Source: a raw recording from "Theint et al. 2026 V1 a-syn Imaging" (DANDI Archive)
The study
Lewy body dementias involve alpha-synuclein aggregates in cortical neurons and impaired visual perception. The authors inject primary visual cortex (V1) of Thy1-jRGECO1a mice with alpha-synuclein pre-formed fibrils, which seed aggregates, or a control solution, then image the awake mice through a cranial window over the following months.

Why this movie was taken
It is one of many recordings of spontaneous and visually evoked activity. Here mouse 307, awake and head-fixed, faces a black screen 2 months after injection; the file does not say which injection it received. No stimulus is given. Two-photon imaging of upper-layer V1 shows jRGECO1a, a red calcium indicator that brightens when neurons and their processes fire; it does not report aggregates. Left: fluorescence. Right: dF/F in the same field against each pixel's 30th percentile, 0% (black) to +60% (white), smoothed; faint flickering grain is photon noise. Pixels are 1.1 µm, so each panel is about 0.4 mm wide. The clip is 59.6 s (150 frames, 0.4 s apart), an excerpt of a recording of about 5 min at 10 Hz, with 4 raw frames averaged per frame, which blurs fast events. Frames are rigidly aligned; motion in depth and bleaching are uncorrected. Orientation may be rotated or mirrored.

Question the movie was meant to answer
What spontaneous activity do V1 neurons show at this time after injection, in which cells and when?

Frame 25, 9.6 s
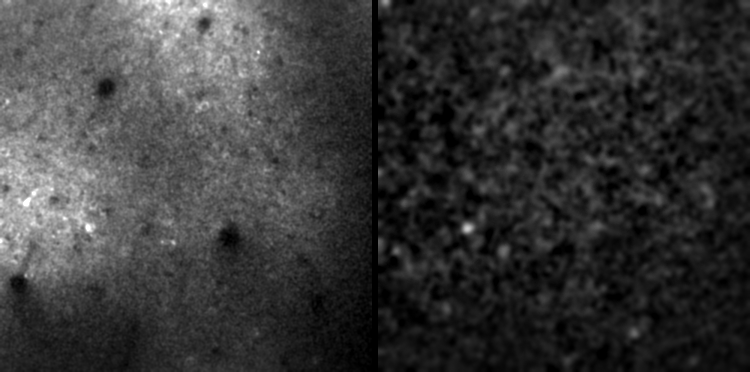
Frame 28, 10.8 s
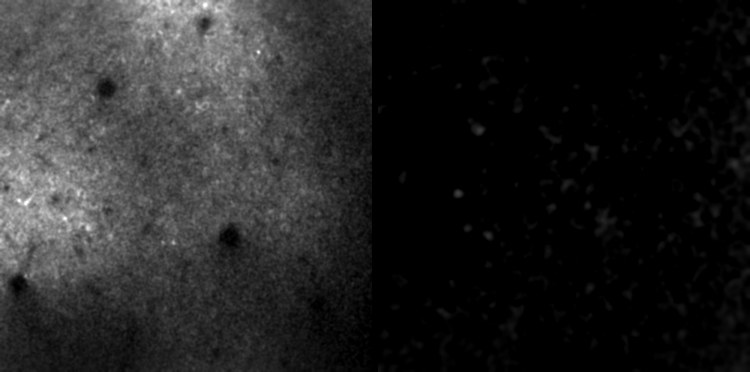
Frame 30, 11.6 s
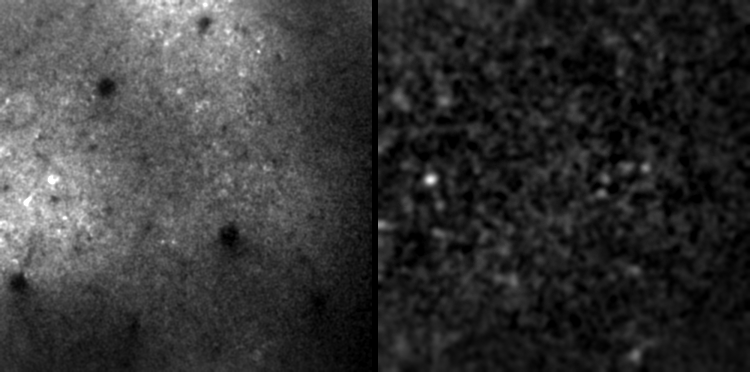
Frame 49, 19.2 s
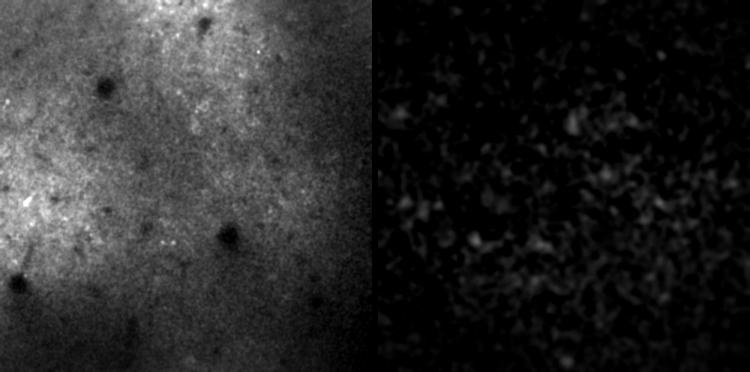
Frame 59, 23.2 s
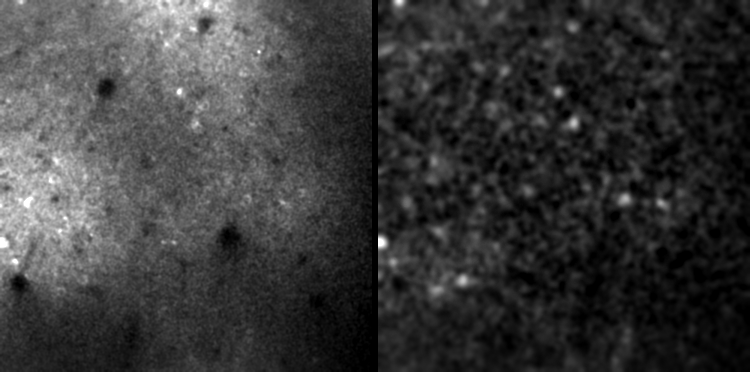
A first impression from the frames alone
Field-wide lulls come in doublets that recur about every 12 s. Seen: of the lulls timed in the notes, eight fall into pairs at 9.2/10.8, 21.2/22.4, 33.6/34.8 and 46.0-46.4/48.4 s. The members of a pair are 1.2-2.4 s apart, and the first members are 12.0, 12.4 and 12.4 s apart. The notes treat each lull separately and do not mention this spacing. Known: arousal and vascular tone fluctuate on time scales of roughly ten seconds or longer. Inference: a slow state rhythm may gate brief, sharp withdrawals of shared input, because each drop takes only 0.4-0.8 s, which is fast for blood-volume change. Against it: this is a post hoc pattern of four cycles. The 26.8 s lull after the population event, the dim stretch near 18-19 s and the mild dip at 55.6-56.0 s lie off the cycle. Stereotyped movement bouts or an instrument cycle could also produce it.

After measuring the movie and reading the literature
Field-wide dips are real; 12-second pairing remains unproven
In one minute of recording from an awake mouse's visual cortex, the diffuse glow dips briefly across the whole field and four pairs of dips fall about 12 s apart, but a fifth pair does not follow, only one of five other recordings shows a loose version, and the minute is too short to tell a slow rhythm from chance.

Two things are unresolved at the outset. The clip is 60 s of a 300 s recording and holds at most five 12 s cycles, so excerpting alone could have produced this pattern; and no pupil, running or tissue-free signal accompanies it. The source paper could not be opened.

The diffuse glow in this field comes largely from unresolved axons and dendrites, so a brief fall across it may mean that shared input weakened. The lulls themselves are there: 8 of 8 named lulls are minima in 9 of 9 sub-fields, 4-14% deep against 2.4% scatter. Deep dips (8% or more) also occur several times in 4 of 5 other movies and once in the fifth, though often more slowly. In the main movie the steadiest bright puncta keep their excess while background falls 9.9%, which speaks against a gain change. That is not unanimous: all puncta together fall 2.9%, fine structure falls with the mean, and in mouse 458 puncta dim with the background. Depth motion and blood were not excluded. Neuropil activity is therefore the favoured but untested cause.

The 12 s pairing is weaker. The timings quoted are right. Yet the third deepest lull, at 26.8 s, lies off the beat, and the one further cycle the clip could show, at 58.2-58.6 s, did not come. The autocorrelation at 12.4 s is 0.128, p=0.72, and the spectrum at 12.3 s gives p=0.08. Free-period phase-locking gives p=0.03-0.28.

These tests do not refute a loose cycle: with 1 s jitter and extra dips the autocorrelation would detect only 12%. And some results favour the reader. Four consecutive, similarly spaced pairs appear in 1.3% of surrogates with period left free, and the chain survives other detrending windows. Mouse 598, also spontaneous at 2 months, shows four pairs 11.6-14.0 s apart (surrogate rate 2.0%), though only at single thresholds and with its deepest dip off the beat. The other four movies show none, and the five combined are not significant at 12.3 s (p=0.37 and 0.14). The pair rule came from this movie and the tolerance from mouse 598, so these rates are optimistic.

The nearest paper opened, PMC5519560, describes coherent V1 neuropil fluctuation; a fraction of visual-cortex cells with slow periodic activity is also reported (PMC10781645). Only the pairing and period would be new, and I put that at 15%. Nothing here bears on alpha-synuclein, because the injection is not stated.

Conclusion: real, field-wide lulls; a 12 s doublet rhythm is neither shown nor excluded, and chance arrangement is the likelier reading.

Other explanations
1. A loose slow state or movement cycle of about 12-13 s: about 18%. For: surrogate rarity, mouse 598. Against: fifth cycle absent, off-cycle lulls, 0 of 4 remaining movies; no behaviour recorded in the files given.
2. Laser or detector gain making the dips: about 5%. For: fractional drop 9-12% in all brightness bins, vessel cores down 6-11%, structure slope 0.79; in mouse 458 all puncta fell 10.1% with an 8.6% background fall. Against: steady puncta do not dim in the main movie. Tissue-free background was not available.
3. Axial motion: about 7%. Against: template correlation at dips 0.789-0.809 against 0.798 +/- 0.011 elsewhere, shifts 0.3 px or less. Template correlation does vary with brightness over the whole movie (r=-0.38), and I had no positive control for depth shifts, so it is not excluded.
4. Haemodynamic occlusion: about 5%. GFP controls show about 1% at locomotion onset in V1 layer 2/3 and comparable-to-sensor sizes in many instances (PMC12119086). Against: sparing of steady puncta and short dips in the main movie; vessel diameter was not measured.

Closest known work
Nearest: PMC5519560 (opened, passages): two-photon V1 neuropil fluctuates coherently to at least 200 µm and depends on brain state. Same: field-wide shared neuropil signal. Differs: no lull doublets or 12 s timing in the passages read; OGB and GCaMP6s, gratings. Left as new, if real: pairing and a period near 12 s.
PMC10781645 (opened, passages): a fraction of visual-cortex cells show ultraslow periodic calcium activity, in mice running in darkness, without entorhinal-type sequences. Differs: cells rather than neuropil lulls.
PMC12119086 (opened, passages): haemodynamic artefact in two-photon GFP imaging.
PMC8643497 (opened, passages): fibril-seeded mice, somatosensory cortex, raised whisking-related correlation; no lull rhythm in the passages read.
PMC10238096, PMC4922613, PMC10089924 (search openings only): arousal-linked signals, global haemodynamic fluctuation, state-dependent synchrony.

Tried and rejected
My first reading, that the cycle was simply not real, was withdrawn: the autocorrelation test has 12% power for a loose cycle, and mouse 598 has a similar chain. My first claim that the chain exists only at 3.5-4% thresholds held only for one detrend.
Saturated puncta could have faked 'no dimming', so the test was repeated on unsaturated ones. Steady-puncta change against background change: main +2.7 +/- 1.7 vs -9.9%; 307 1 month -0.2 +/- 2.9 vs -7.9; 641 -1.3 +/- 1.9 vs -11.2; 598 -2.2 +/- 2.5 vs -15.7; 458 -5.3 +/- 2.1 vs -8.6; 307 5 months -2.4 +/- 3.0 vs -9.6. So sparing is clear in 5 of 6 by more than 2 SE and not in 458; all-200 puncta fell 6-10% in 641, 598 and 458.
Partial scan-line loss rejected: dips have similar depth from top to bottom. Excerpting could have produced the pattern: 60 s of 300 s holds four or five cycles. Averaging four raw frames blurs dip duration and could alias faster signals; not testable here. Neither display clipping (0.05% saturated) nor the dF/F panel is needed, since dips are in the left panel.

